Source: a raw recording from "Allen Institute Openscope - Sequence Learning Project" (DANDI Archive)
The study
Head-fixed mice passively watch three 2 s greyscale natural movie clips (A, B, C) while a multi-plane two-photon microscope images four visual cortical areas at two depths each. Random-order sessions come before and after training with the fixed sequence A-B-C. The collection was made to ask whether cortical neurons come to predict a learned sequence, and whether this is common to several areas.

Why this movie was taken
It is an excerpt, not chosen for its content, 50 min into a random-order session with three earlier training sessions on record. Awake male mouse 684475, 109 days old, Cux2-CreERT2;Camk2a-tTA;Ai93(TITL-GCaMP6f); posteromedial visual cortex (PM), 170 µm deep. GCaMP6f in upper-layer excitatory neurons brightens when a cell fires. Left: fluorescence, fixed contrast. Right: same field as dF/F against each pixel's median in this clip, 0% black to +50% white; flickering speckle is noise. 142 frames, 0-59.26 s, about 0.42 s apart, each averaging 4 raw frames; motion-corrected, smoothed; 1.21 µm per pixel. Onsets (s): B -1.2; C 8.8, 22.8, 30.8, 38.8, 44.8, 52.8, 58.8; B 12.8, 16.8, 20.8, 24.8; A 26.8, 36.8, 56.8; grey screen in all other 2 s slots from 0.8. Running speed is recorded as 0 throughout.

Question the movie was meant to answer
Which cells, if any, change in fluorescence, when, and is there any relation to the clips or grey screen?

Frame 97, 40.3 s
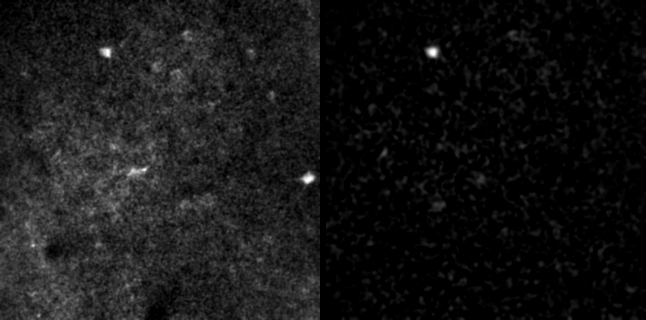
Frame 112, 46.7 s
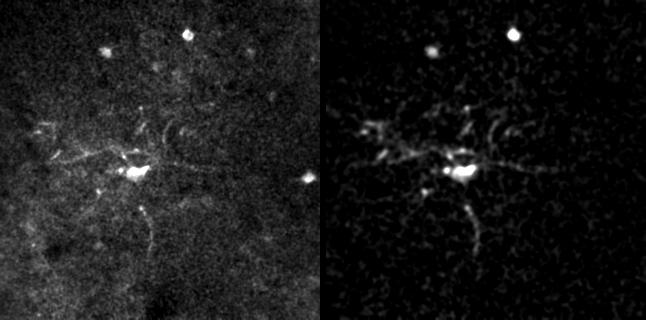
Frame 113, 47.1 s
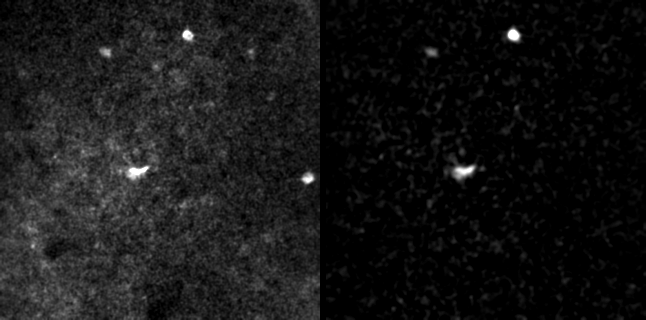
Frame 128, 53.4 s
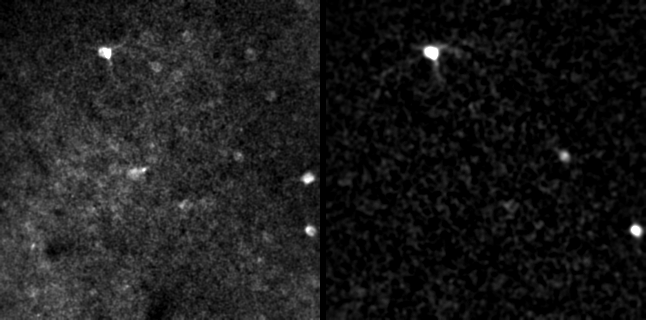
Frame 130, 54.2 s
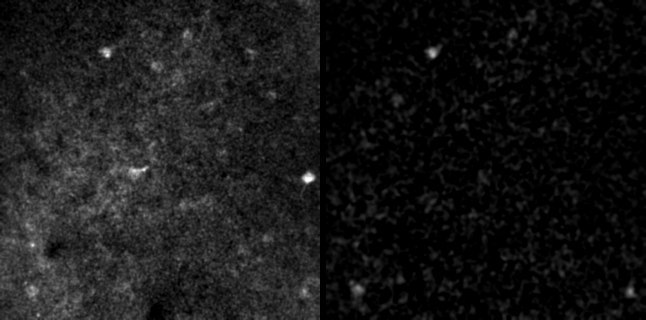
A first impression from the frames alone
Dendritic pattern lights without a soma, then the same branches fill with the cell body one C later, both near the end of C. Seen: at 41.6-42.0 s a distant group of short branches and a process running just beside the central body are raised while the body is not. At 46.7 s the same distant group and the same process beside the body reappear inside a wider arbour with the body saturated. Note 10-11 timing puts the first faint sign at 40.8 s, as C ended, and the full event 1.9 s into the next C, so both may begin late in C; nothing comparable was noted in the C ending at 54.8 s. Inference: the first event may be a branch-restricted dendritic event that failed to fire the soma, with somatic recruitment on the next presentation. A second cell whose branches or axon overlap the first is the main alternative. Only part of the arbour lit the first time, which favours a local event or a different cell over a weak backpropagating spike.

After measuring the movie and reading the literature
Branches flash alone, then alongside a neighbouring cell
A scattered set of nerve-cell branches in one mouse lit up strongly twice within about five seconds, first with no visible cell body and then in the same image as a nearby cell; most signs suggest that the branches belong to a second neuron outside the imaged plane, but which cell owns them could not be tested directly.

The tests that would settle ownership could not be run: no stack, no neighbouring plane, no raw-rate frames and only 59 s of the session. What follows concerns one branch group and one cell.

The event itself is real. At 41.6 s a scattered set of short branches, spread over about 110 um around and left of the central bright cell, rises to 20 SD while the cell's body is at baseline. At 46.7 s the same set returns, now with the body up 38% and a wide radial arbour. The patterns share 409 of 730 px, against at most 182 in 1632 shifted placements, and the frames moved by no more than 0.3 px. The timing claim fails in part: the strong first event is 0.8 s into grey. The set shows a late-C signal in 2 of 6 complete C clips and the body in 1 of 6.

Does the set belong to the central cell? Most signs say no. When the set is brightest, 14 of 15 other pieces of the arbour are below 2 SD. Subtracting the scaled first pattern leaves a tidy radial arbour, and the three measurable segments of the set do not point at the body. Most of the set rises faintly again at 47.5 s while the body only decays. Elsewhere in the field another group without an identified body repeats in five events. Dendrites of out-of-plane neurons are the ordinary source of such flashes.

Other measurements weaken this. The set scales by one factor, about 0.66, in all eight components, but so do the branches of one known cell, while a second known cell changes with distance; uniform scaling therefore does not decide. One of 15 arbour pieces reaches 4 SD in the first event. The second neuron's body was not found. In the other movies body-led branch lighting holds for 8 of 8 frames in one cell and 3 of 4 in another. The central cell's only event also shares a frame with the set. A cell near the top, with 6 of 6 events late in C, suggests shared drive, but that cause is inferred, and four-frame averaging can hide up to about 0.4 s between the two.

The nearest opened paper, PMC6821494, finds soma-independent events rare in L2/3 dendrites; PMC6974354 shows L5 tuft branches firing together, and PMC10192216 notes dendrites traversing the plane in this mouse line. No paper on this dataset was found. What remains new is one unresolved example. I put two neurons at about 75% and the novel one-neuron reading at about 13%.

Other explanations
(1) One neuron; first event a multi-branch dendritic event without somatic spikes (about 15%). For: exact return of the pattern in X's only event; one Y segment about 21 px from the body; one X piece at 4 SD at frame 100; uniform scaling does not exclude it. Against: most of X is silent while separate segments on several sides light together; soma-independent events are rare in L2/3 (PMC6821494).
(2) One neuron; weak backpropagating spike visible only in dendrites (about 3%). For: in L5, dendritic signals can exceed somatic ones for a single spike (PMC6974354). Against: most branches near X are silent, Y is larger at frame 100 than with X's +38% event, body at baseline.
(3) Crosstalk from another plane of the multi-plane microscope (about 5%; also a second cell). The record does not say whether the frames are demixed; untested.
(4) Axon of another cell (about 1-2%): short thick segments look dendritic, not proved.
(5) Motion, focus or display artefact (<1%): shifts <=0.3 px. Averaging 4 raw frames cannot create the body-free event, but can make X and Y look simultaneous at frame 112 when up to about 0.4 s apart.

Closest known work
Nearest, PMC6821494 (opened): mouse motor cortex, soma and dendrites of identified cells. Same: asks whether dendritic calcium occurs without the soma; in L2/3 it was rare (0.037 above the false-positive rate), and a branch-only event is illustrated in an L5 tuft. Differs: known morphology; here ownership is unknown. Left as new: only this one unresolved example in PM, no new principle.
PMC6974354 (opened): V1 L5; branch-specific transients under 3% and whole tufts fire together. Same: segments of one cell light as a unit. Differs: L5, traced cells.
PMC10192216 (opened): same mouse line and programme; dendrite segments often intersect, dendrites vertically traverse the planes, and discontinuous segments may form one ROI. Same: anatomical basis of the two-cell reading. Differs: V1 tufts, no such event singled out.
PMC8979587 (search abstract only): branch-specific failure of backpropagation calcium in L2/3 slices; does not explain a silent body.

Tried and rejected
Uniform scaling as proof of two cells: dropped as decisive after the known-cell control. Shifted-overlap test: supports recurrence, not ownership. Search for a compact body sharing Y's trace: regions above r 0.45 were mostly Y's own segments plus a few small patches; none was a body. The cell at x188, y35 fires in four C clips without Y, so is not its owner. Raised number of soma-like components at frame 112: not seen. 'A cell with its body in plane never lights branches alone': narrowed; the top-left cell has its body above 4 SD in 7 of 7 branch frames, but at frame 45 a faint pattern matches its arbour (r 0.28) with the body at 3.8 SD. The diffuse top-left group (frames 36, 45, 65) was otherwise uninformative. Literature on mesoscope crosstalk: nothing usable.

